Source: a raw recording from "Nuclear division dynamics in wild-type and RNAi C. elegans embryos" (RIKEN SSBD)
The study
A collection of 3D time-lapse recordings of early C. elegans embryos, either wild type (N2) or with one gene silenced by RNAi, made to measure nuclear division dynamics.

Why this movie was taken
It is one recording of many, not chosen for what it shows, and may be uneventful. It films one embryo after RNAi of cpf-2 (F56A8.6); the collection also has wild-type embryos for comparison. Imaging is label-free DIC, so there are no fluorescent markers and grey levels show optical relief, not the amount of any molecule. The six panels are six focal planes of the same embryo, 3.5 µm apart, in reading order (top row left to right, then bottom row); a nucleus can pass from one panel to the next. Scale 0.158 µm per pixel. 180 frames, 40 s apart, from 0 to 119.3 min of recording; time since fertilisation is not recorded. Anterior is not marked. Each frame was shrunk and divided by its median brightness, so overall brightness changes between frames cannot be interpreted. 32 frames are missing and appear black; these gaps are not biological events. How effective the RNAi was is not stated.

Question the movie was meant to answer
When and where do nuclei divide in this embryo after cpf-2 RNAi, and does their division timing or arrangement differ from wild type?

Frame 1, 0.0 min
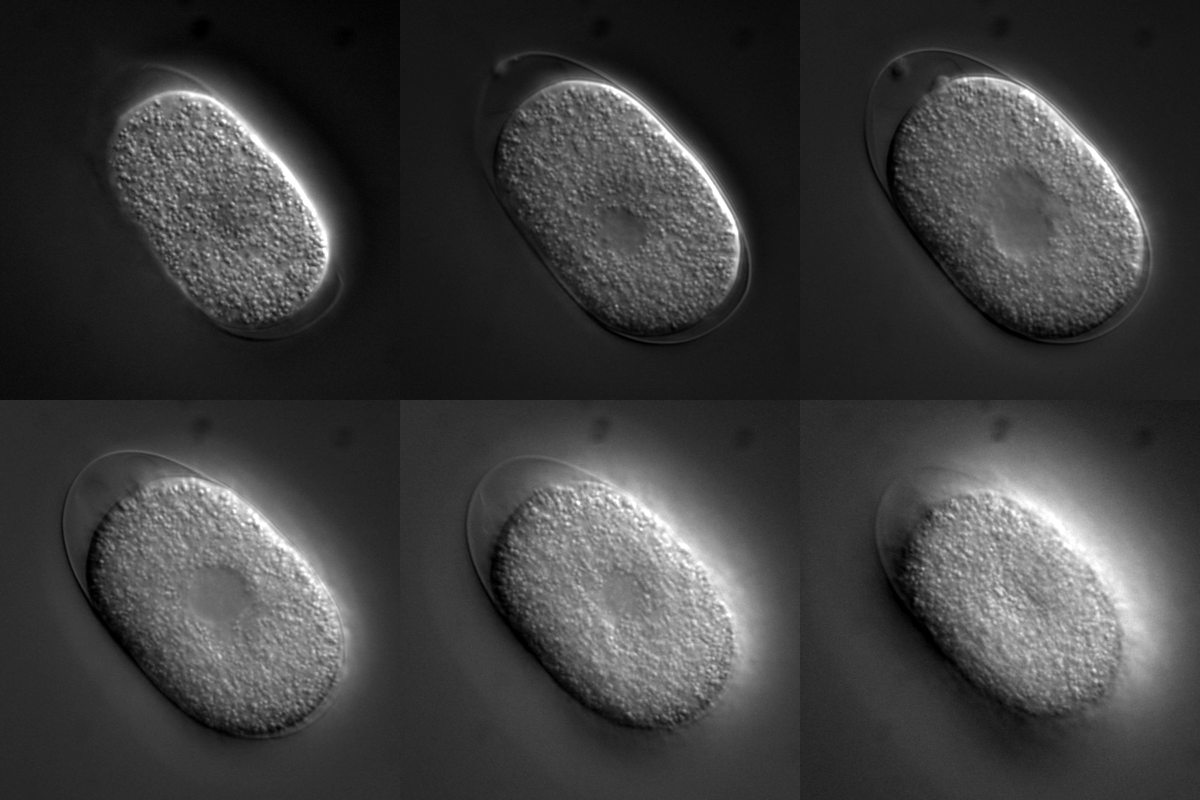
This is a one-cell C. elegans embryo inside its eggshell, a large cell packed with yolk granules and lipid droplets that give DIC its grainy relief. Organelles that exclude the granules, such as nuclei and the spindle with its asters, appear as smooth clearings. Normally the egg and sperm pronuclei meet, move to the cell centre and rotate with their centrosomes. The spindle then forms and is pulled posteriorly, so the zygote divides into a larger AB and a smaller P1, and AB divides before P1.

RNAi here targets cpf-2, which encodes a CstF-64-like factor for cleaving and polyadenylating mRNA 3′ ends. Because early divisions run largely on maternal products, depletion would probably act through mRNAs made in the germline, and division timing and placement are the readout.

The zygote is still undivided. A single granule-free zone lies near its centre, spanning several focal planes, with no furrow and no second nucleus apart from it. Its ragged, slightly elongated outline in the third plane suggests joined pronuclei with their centrosomes or an early spindle, so mitosis is probably close or just starting. Small bodies at the end with the wide gap under the shell may be polar bodies, which would tentatively make that end anterior.

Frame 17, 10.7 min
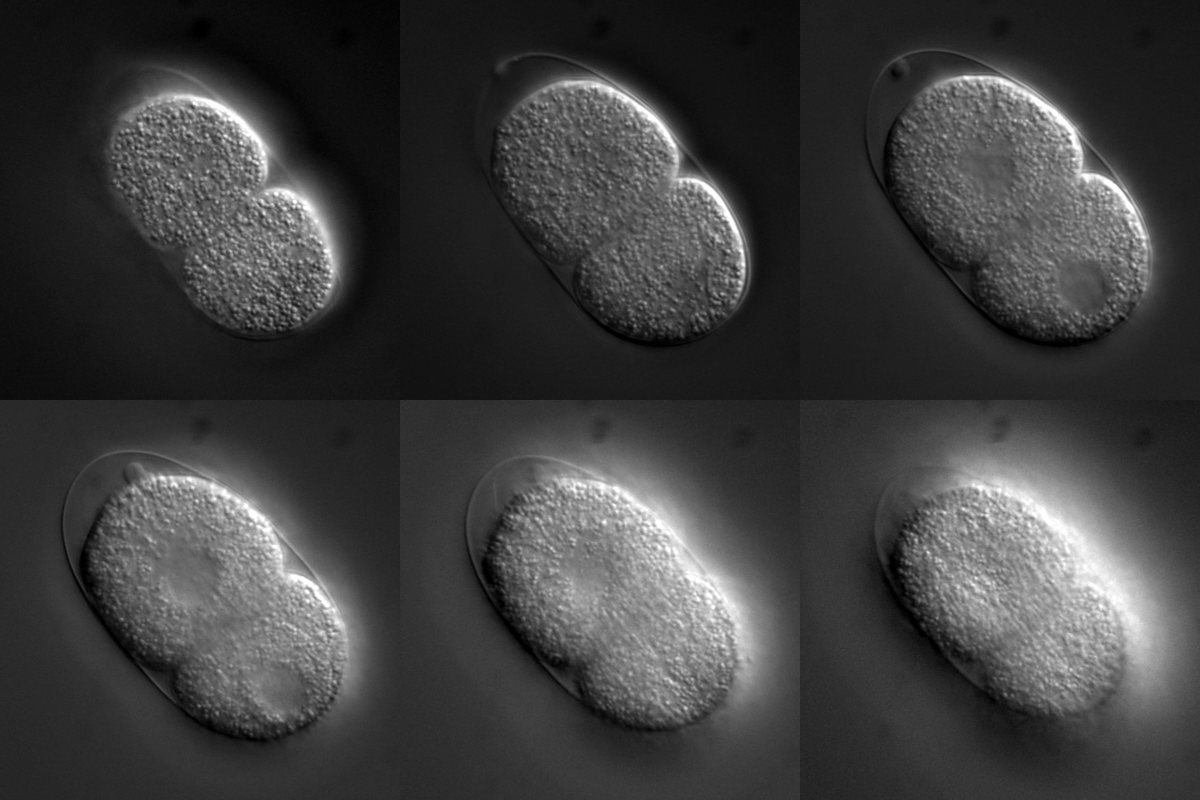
The zygote went through mitosis and divided unequally, so the embryo now has two cells in interphase. The central clearing lost its sharp outline by 2.0 min, consistent with nuclear envelope breakdown. By 3.3 min a faint clear zone lay along the long axis and toward the future smaller cell, as expected when cortical dynein pulls the spindle posteriorly.

The furrow appeared between 3.3 and 5.3 min, deep on one side and only shallow opposite. The second side caught up by 7.3 min. Lopsided closure is also common in wild-type zygotes, where the actomyosin ring constricts off-centre.

The larger cell lies at the end with the presumed polar bodies, strengthening the case that this end is anterior and that the cells are AB and P1. Each cell has a clearing again: a round nucleus far back in P1 and a more diffuse one near the centre of AB. The unequal cleavage indicates that PAR-dependent polarity and spindle positioning are working, with no obvious cpf-2 RNAi defect so far.

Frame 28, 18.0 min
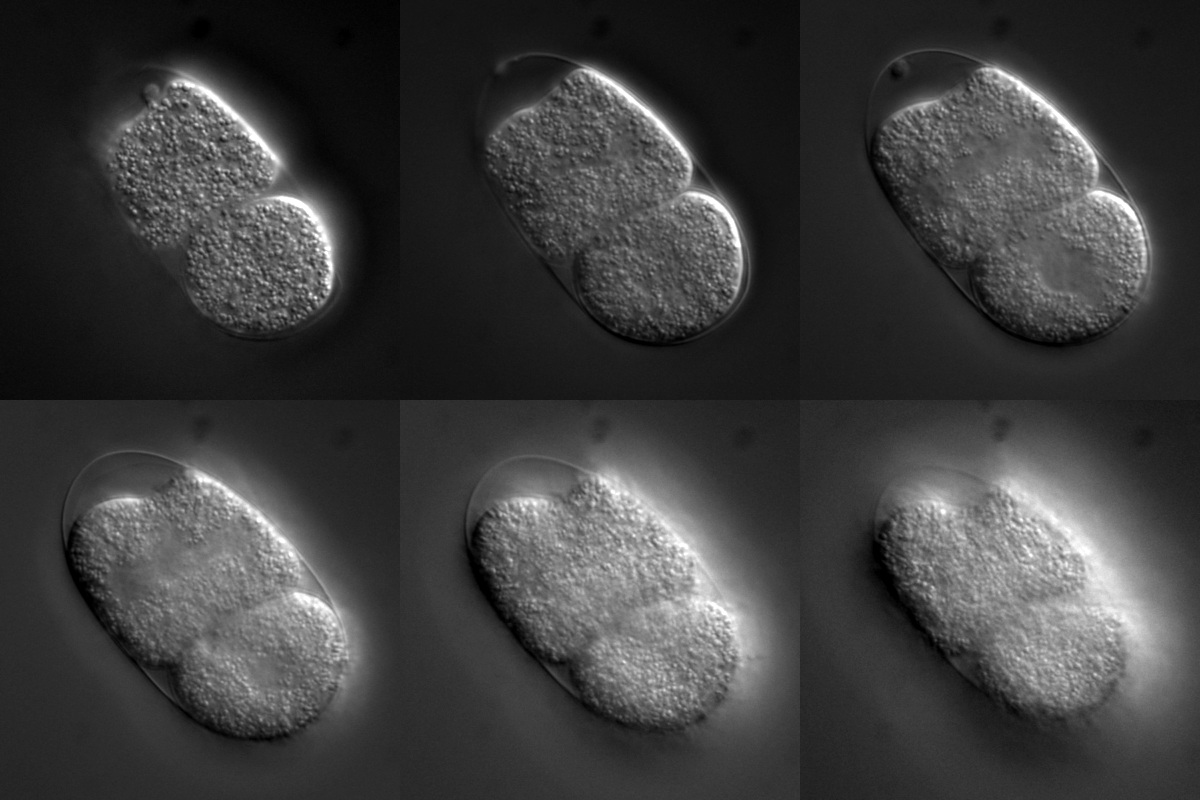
AB has gone through mitosis ahead of P1 and is now starting cytokinesis. Both nuclei became larger and rounder up to 13.3 min, and the P1 nucleus moved from the posterior cortex toward the middle of its cell. AB's nuclear outline faded between 15.3 and 16.7 min, consistent with envelope breakdown, while P1's nucleus stayed large and distinct.

By 18.0 min AB has widened across the embryo, pressing on the shell. Its anterior surface is notched through several planes and a clear zone spans its width, as expected of a transverse anaphase spindle with a new furrow. P1 has rounded up and its clearing is now ragged, so it is probably entering mitosis.

AB leading P1 by roughly 1–2 min fits the wild-type order, which in other work reflects AB's greater supply of mitotic activators such as PLK-1 and stronger checkpoint delay in P1. Breakdown-to-breakdown time from zygote to AB is about 14 min, so no clear cpf-2 delay appears.

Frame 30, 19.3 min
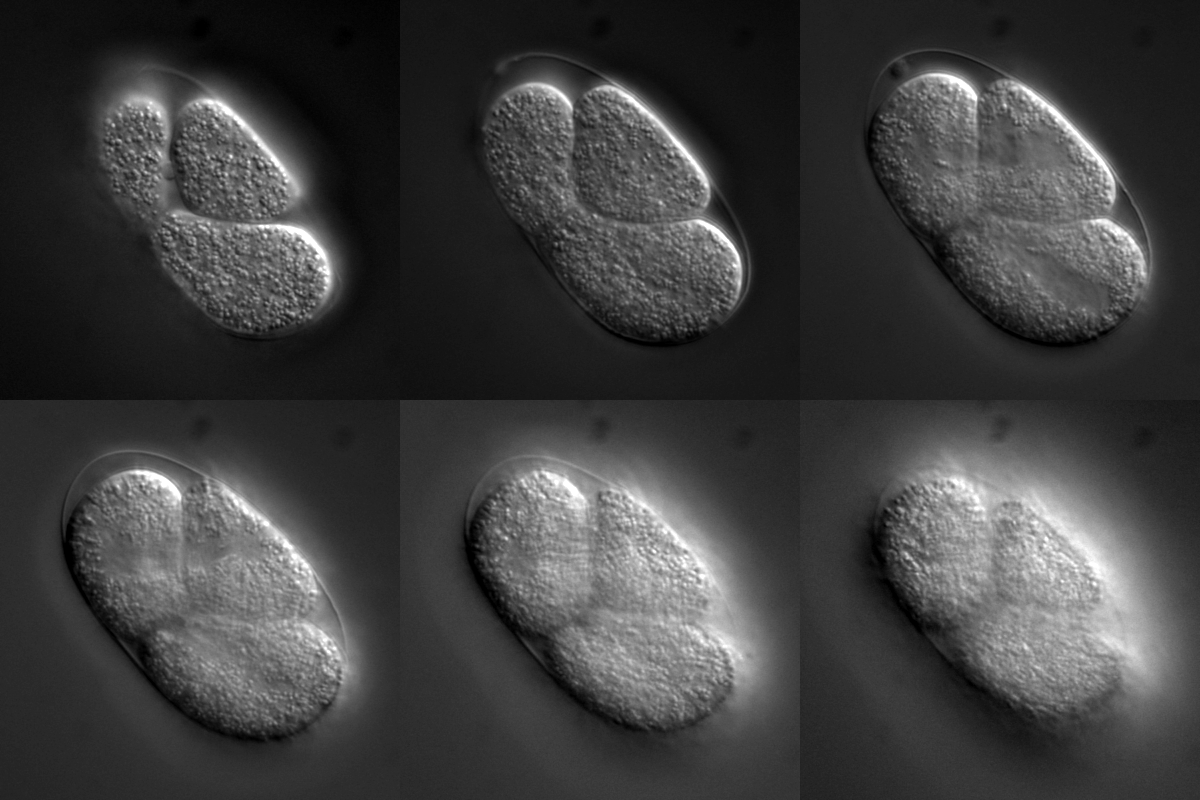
AB has nearly or fully completed cytokinesis, and P1 has moved further into mitosis. In 80 s AB's anterior notch deepened into a partition that reaches P1 in most planes, though closure there is hard to judge. Pale zones in both AB daughters probably mark asters and reforming nuclei.

P1 has changed from round to elongated, and its ragged clearing has stretched into a band roughly along the embryo's long axis. That fits an elongating spindle, probably near anaphase, but P1 has no furrow yet.

The AB daughters lie obliquely: one fills the anterior end, while the other extends backward along one side and P1 reaches forward along the opposite side. In wild type, the lengthening AB spindle skews within the confining eggshell, making the dorsoventral axis visible. By that rule, the backward daughter is probably ABp (dorsal), the other ABa, and P1's forward end the future ventral EMS. Order and geometry still look normal.

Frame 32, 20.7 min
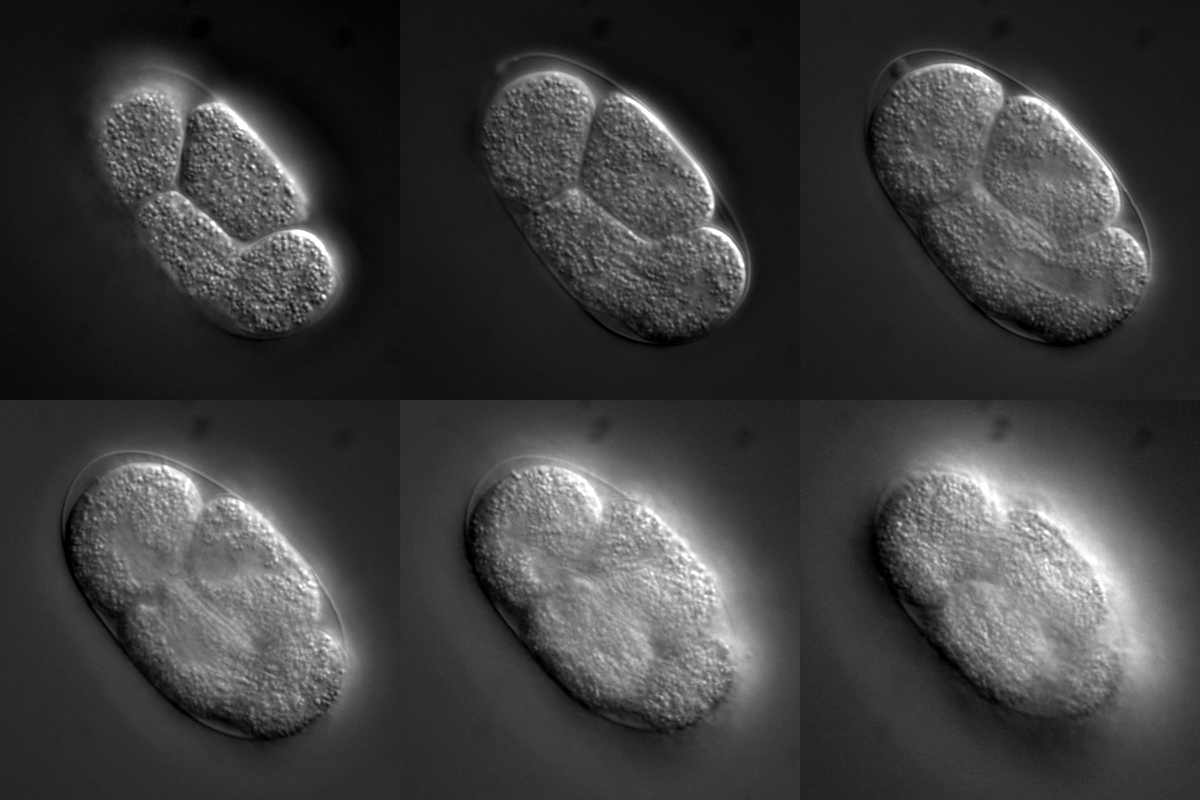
P1 is now in late anaphase and probably starting cytokinesis, about 2–3 min after AB's furrow. P1 has lengthened along the embryo's long axis, and its clear spindle zone has stretched with it. A shallow dent facing ABp at 20.0 min has become a sharp notch by 20.7 min, separating a rounded posterior lobe from a longer forward lobe. The side against the eggshell has no clear matching notch, so the furrow is probably one-sided, though pressure from ABp may contribute to the dent. The notch lies toward the posterior, as expected for an unequal division into a larger EMS and smaller P2.

P1's forward lobe pushes beneath ABp and against ABa. Meanwhile the boundary between the AB daughters has tilted and ABa has rounded up, so the cells are moving toward the rhomboid four-cell arrangement. Clearings near the ABa–ABp boundary are probably reforming nuclei. Division order and geometry still resemble wild type.

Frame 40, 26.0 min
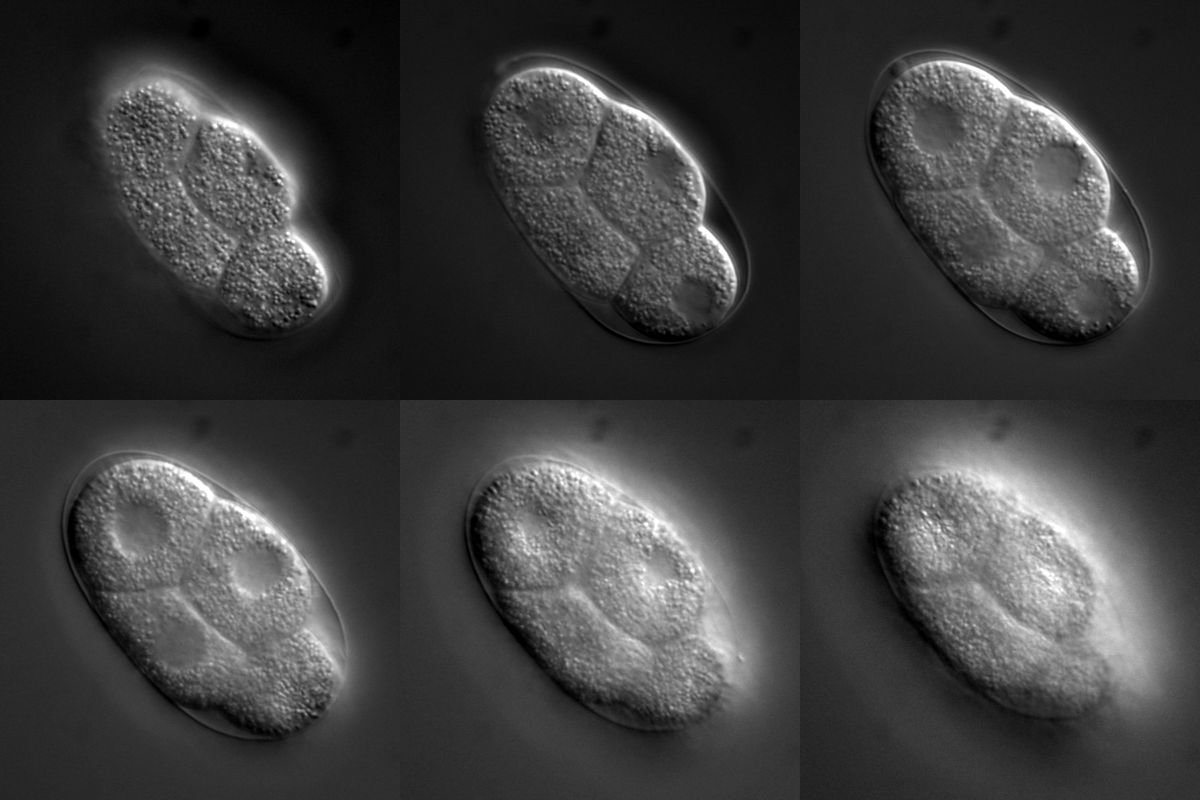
The embryo has completed the four-cell stage, with ABa, ABp, EMS and P2 now all in interphase. P1's notch had become a partition by 21.3 min in the upper planes, confirming a real cleavage furrow rather than just a dent pressed in by ABp. It leaves a larger EMS and a smaller P2, so P1, like the zygote, divided unequally.

Nuclei re-formed and grew into smooth, granule-free discs as their envelopes resealed and imported material. Those of ABa and ABp are now the largest and clearest, fitting their 2–3 min lead; EMS's is fainter, and P2's sits toward the posterior.

P2 was nearly spherical until about 24 min, then flattened against ABp and EMS as the cells' junctions broadened, probably through relaxing cortical tension and adhesion after cytokinesis. In wild type, these contacts let P2 signal through Notch to ABp and through Wnt to EMS; DIC cannot show that signalling. The rhomboid arrangement and division order still show no obvious cpf-2 defect.

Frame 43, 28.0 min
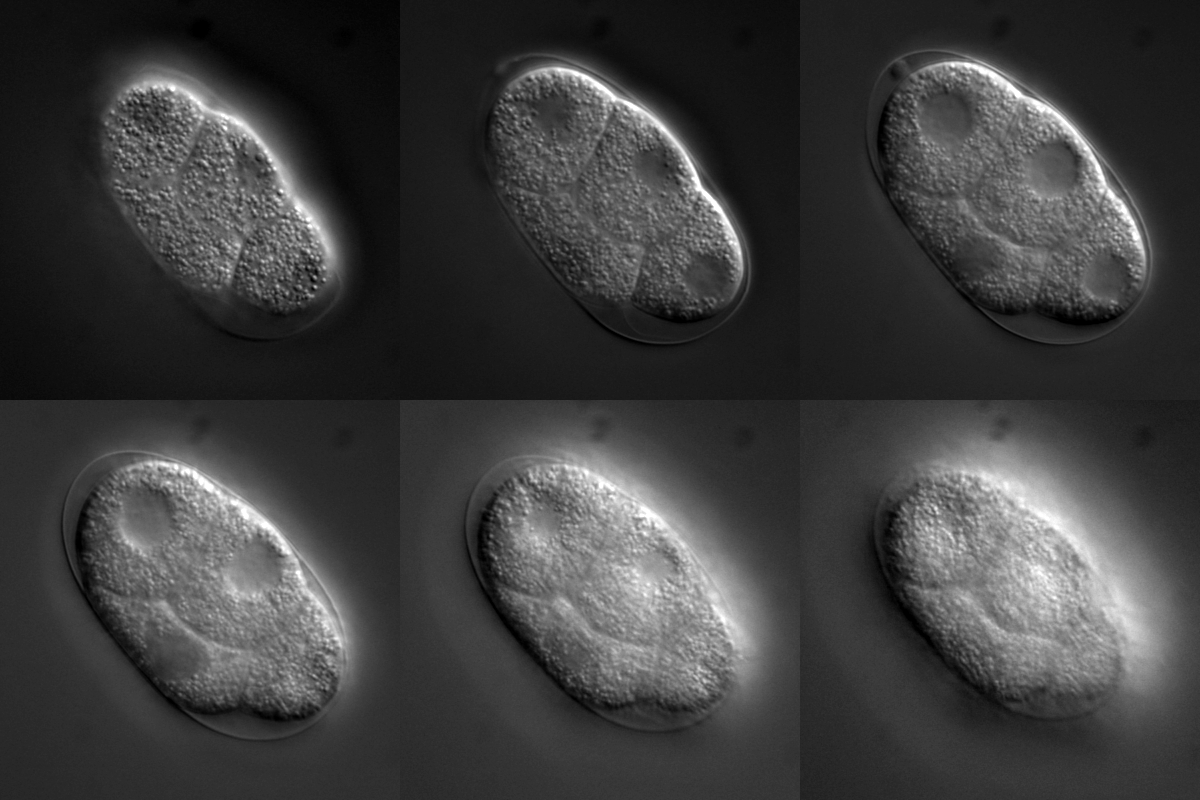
All four cells are still in interphase, or at most early prophase, while the embryo settles into a more compact arrangement. Every nucleus keeps a smooth, granule-free outline. EMS's has become easier to see, as expected if it is still growing behind ABa and ABp, and P2's stays close to its posterior cortex.

The main change is mechanical. The deep cleft between ABp and P2 has become shallow, while a notch between EMS and P2 now indents the opposite, ventral side, and fluid space has opened there and ahead of ABa. P2 has therefore probably swung dorsally against ABp, and the cells have shifted together inside the rigid shell. Broadening adhesion and changing cortical tension could drive this, though a small roll of the whole embryo may contribute.

ABa and ABp are only about 11–12 min past AB's envelope breakdown, so the absence of mitosis is not yet evidence of a cpf-2 delay.

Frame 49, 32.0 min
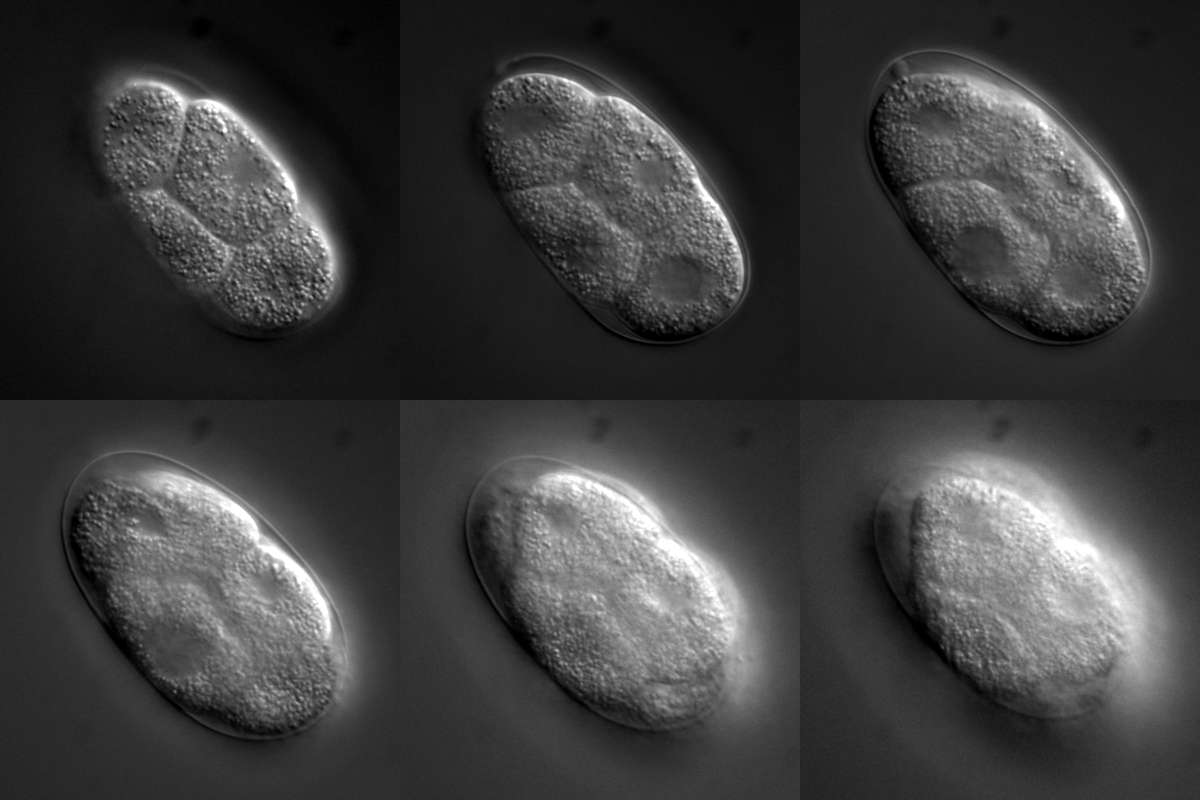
ABa and ABp have entered mitosis together, while EMS and P2 remain in interphase or prophase. The ABa and ABp nuclei lost their smooth edges from about 29.3 min and are small, ragged clearings by 31.3–32.0 min, as expected after envelope breakdown lets granules invade the margin. Breakdown therefore came roughly 14–15 min after AB's, close to the previous cycle, so no obvious cpf-2 delay appears. EMS and P2 instead have large, distinct nuclei, preserving the AB-lineage lead.

ABa's clearing persists through several focal planes, so its spindle may lie partly along the viewing axis, as in wild type, where these cells divide roughly left–right. No cleavage furrow is certain.

The cells also shifted inside the shell, mostly between 30.0 and 31.3 min: the ventral EMS–P2 notch shrank, the upper-plane boundaries sharpened, and fluid space opened beside ABa in deeper planes. Mitotic rounding of ABa and ABp probably contributes, but some rolling of the whole embryo is likely.

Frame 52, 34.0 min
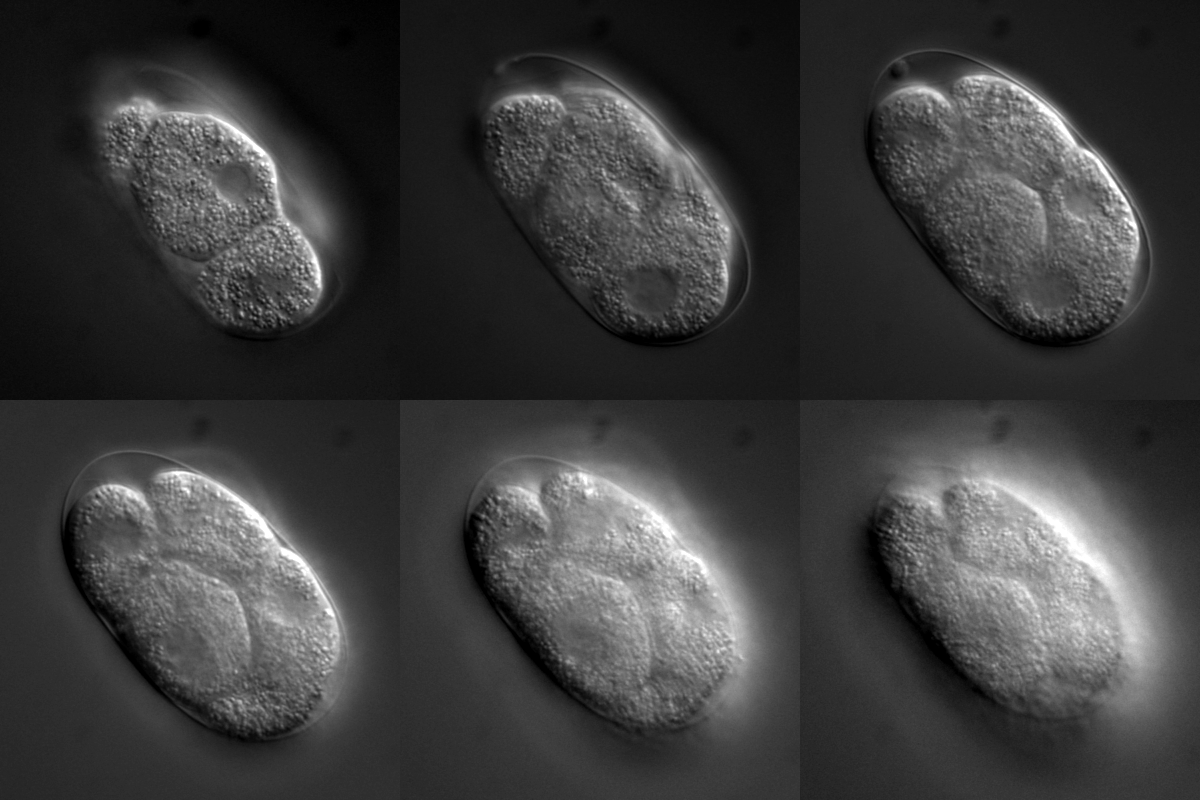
ABa and ABp have gone through anaphase and are finishing cytokinesis, giving about six cells. A deep cleft opened at the anterior after 32.7 min and persists through several planes, so it probably separates the ABa daughters. ABp's division lies mostly along the viewing axis. One small, smooth nucleus has re-formed in its upper-plane daughter, and another clearing about two planes deeper probably belongs to its sister. This fits the expected left–right division, now completed within about 3–4 min of envelope breakdown, with no obvious cpf-2 delay.

EMS has left the topmost plane and now bulges, rounded, through the deeper ones, while the upper ABp daughter spreads over its former place. In wild type, cortical flows skew the AB spindles and move the left daughters anteriorly. Similar skewing may contribute here, but rolling of the whole embryo remains possible. EMS's clearing has lost its sharp rim, suggesting mitotic entry, though defocus could also blur it. P2 still has a distinct nucleus, consistent with EMS dividing before P2.

